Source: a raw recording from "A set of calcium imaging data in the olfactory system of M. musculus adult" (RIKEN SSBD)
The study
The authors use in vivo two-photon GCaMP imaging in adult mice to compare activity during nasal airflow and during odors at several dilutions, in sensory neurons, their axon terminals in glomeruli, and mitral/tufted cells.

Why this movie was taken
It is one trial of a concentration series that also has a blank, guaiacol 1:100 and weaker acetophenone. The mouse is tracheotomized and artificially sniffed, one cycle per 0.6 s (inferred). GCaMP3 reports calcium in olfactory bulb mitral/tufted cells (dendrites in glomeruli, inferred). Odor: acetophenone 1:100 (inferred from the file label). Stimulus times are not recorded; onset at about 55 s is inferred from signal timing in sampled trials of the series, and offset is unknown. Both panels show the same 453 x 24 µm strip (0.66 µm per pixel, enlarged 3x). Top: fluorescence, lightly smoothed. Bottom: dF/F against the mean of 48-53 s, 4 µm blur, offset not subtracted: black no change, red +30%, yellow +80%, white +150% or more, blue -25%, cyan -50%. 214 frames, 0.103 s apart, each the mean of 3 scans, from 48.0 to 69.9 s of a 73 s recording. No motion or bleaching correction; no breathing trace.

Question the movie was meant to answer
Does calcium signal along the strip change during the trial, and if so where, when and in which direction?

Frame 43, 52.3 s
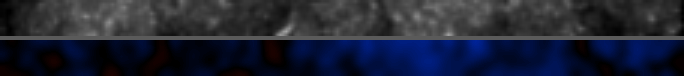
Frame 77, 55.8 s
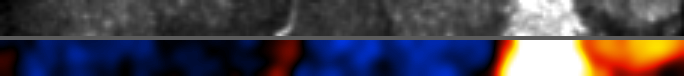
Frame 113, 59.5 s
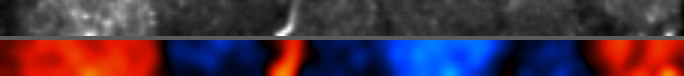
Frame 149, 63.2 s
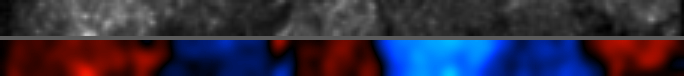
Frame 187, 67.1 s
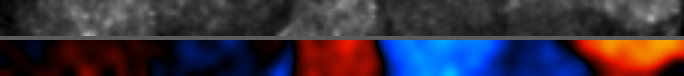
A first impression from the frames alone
Small rim spots in the last patch stay strongly active while the core fades: two compartments with different time courses. Seen: from about 57.4 s, and clearly at 58.6-61.1 s, a few small spots at the lower rim brighten in both fluorescence and dF/F to near the +80% level, while the core falls toward its mean. The rim signal is gone by about 61.7 s, near the switch when the first patch and bright process fall. In the later reactivation the core is active and the rim corner is near or below baseline. The lower end of the kymograph line also stays raised around 59.5-61 s when the upper end does not. The notes treat this patch as one unit. Inference: the rim may hold dendrites or somata of different tufted or mitral cells, or the edge of another glomerulus whose response resembles the first patch.

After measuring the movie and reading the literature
Edge spots brighten late as the patch fades
In one recording from a mouse olfactory bulb, small spots at the very edge of the image lit up more than a second after the patch beside them and stayed bright while it faded; the brightest spot showed no such response in two recordings with weaker odor, which suggests, without proving it, that it belongs to a different unit.

What cannot be tested comes first. Only one trial at acetophenone 1:100 is available, the rim lies outside the strip in blank and guaiacol, and no z-stack or wider field shows where the spots lead. Origin and tuning are therefore inferred.

The observation itself holds in 1 of 1 trial. The core of the last patch rises at the inferred odor onset (55.2 s), peaks near +170% and returns to near baseline by 61 s. The right rim spot is flat for about two sniffs, climbs over about four, holds above +200% and falls at about 61.6 s, probably odor offset. The left spot starts earlier, at 55.6 s, and reaches a similar height. Right spot and core are anticorrelated in the window (-0.78 raw, -0.84 detrended), though the left spot and core are not (-0.03). The change is visible in raw fluorescence, follows the artificial sniff and is not accompanied by measurable shift beyond a fraction of a pixel in sub-pixel fits.

Two weaker trials separate the right spot from the core. At 1:900, well aligned and with similar baseline, the core responds at +105% and the spot at -1%. At 1:2700 it is again absent (-12%), but the baseline there is about 1.6 times brighter than at 1:100 and simulated displacement does not explain this, so the plane or resting activity differed. The 1:900 trial carries the argument. A higher threshold is one reading; trial order is another.

Spatially, a component peaking at the same edge pixel returns in all 15 factorizations, and matches the spot closely in the 12 with at least three components. It covers much of the last native row and is brightest where the frame ends.

I infer, at about 75%, that the right spot belongs to a neighbouring glomerulus or its cells. Diverse sister dendrites within the same glomerulus remain at about 20%. Against my reading, the left spot follows the core at weak odor, the right spot rises slightly after odor at 1:900, and the resemblance to the first patch is partial: similar dose dependence and onset, but opposite slow trend during the plateau (sniff-averaged r -0.66).

Recruitment of further mitral/tufted glomeruli at high concentration is in print (PMC11908152). What remains is one instance of late, sustained activity beside a fading patch. The source paper was not found. In practice, the last patch should not be averaged over the full strip height.

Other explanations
1. Same glomerulus, with sister-cell dendrites or compartments of different timing: about 20%. For: such diversity is documented (PMC5890244), left rim is mixed with core. Against: right spot silent at 1:900 while the core is at +105%; sharp boundary in the correlation map; signal strongest where the frame cuts it.
2. Tissue shift or focus change within the trial: below 5%. Against: fitted displacement in frames 93-128 at most 0.25 px (0.17 um) vertically and 0.5 px horizontally in three regions; late right-region drift 0.5-0.75 px. Sniff modulation and reversal at offset also speak against. Axial motion cannot be measured in one plane, and integer registration gave one 1-px vertical reading (0.66 um) in the right region.
3. Display artefact: excluded, since native gray fluorescence at the brightest pixel rises from 0.19 to 0.79.
4. Loss of the response through trial order or plane change, and not concentration: open for the threshold claim. Against, in part: the core still responds in both weaker trials.
5. Resemblance to the first patch as a common input: weak. Same dose dependence for acetophenone (patch during odor +0.64, +0.04, -0.07 at 1:100, 1:900, 1:2700) and onset within 0.2 s, but inside the plateau window sniff-averaged r is -0.66.

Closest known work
Nearest: PMC11908152 (opened, passages): two-photon imaging of mitral/tufted glomeruli over a concentration range, with more glomeruli recruited at high concentration and both monotonic and non-monotonic curves. Same: dose-dependent recruitment of different glomeruli. Differs: awake mice, many whole glomeruli. Left as new: only this one instance of a late-rising, sustained edge unit beside a fading patch.
PMC6397951 (opened, passages): juxtaglomerular onset latency depends mainly on the associated glomerulus. Differs: range about 150 ms, not more than 1 s.
PMC5890244 (opened, passages): sister mitral/tufted cells with temporally diverse, concentration-dependent responses; supports rival 1. Differs: electrophysiology, awake.
PMC3578271 (opened, passages): responsive juxtaglomerular neurons cluster around the parent glomerulus, with more cells at higher concentration. Differs: bulk-loaded dye, cell bodies.
PMC3610170 (opened, passages): mitral/tufted time courses, and diffuse signal from lateral dendrites.
PMC4219419, PMC8059884, PMC6597857: titles and abstracts only.

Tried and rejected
Projection, averaging, excerpting: each frame is the mean of 3 scans, smoothed and enlarged 3x from about 2 um native pixels; this cannot create a rise lasting about 5 s, and the gray values carry it at native scale. It can mix core and rim light, and does so for the left spot. The strip itself cuts the structure, so its size and shape are unknown. The excerpt covers 48.0-69.9 s of 73 s. About 2% of spot values hit the display maximum, so the peak is slightly underestimated.
Alignment of 1:2700: in my first report I said that displacement would leave +130 to +170%. With the full fitted displacement (vertical 0.5-2.25 px, depending on region, horizontal 1.5-2.5 px) it leaves about +95 to +143%, and baseline brightness is not reproduced. This trial is therefore weaker evidence.
Guaiacol proxy: the corner above the spot gave +0.02 against +0.31 at 1:100, but its baseline in the blank is three times higher; rejected as an unreliable match.
Sniff antiphase of spot and core: the core's phase relative to the process changes within the trial; not interpreted.
First corner measurement returned NaN through an indexing error; repeated in a check.

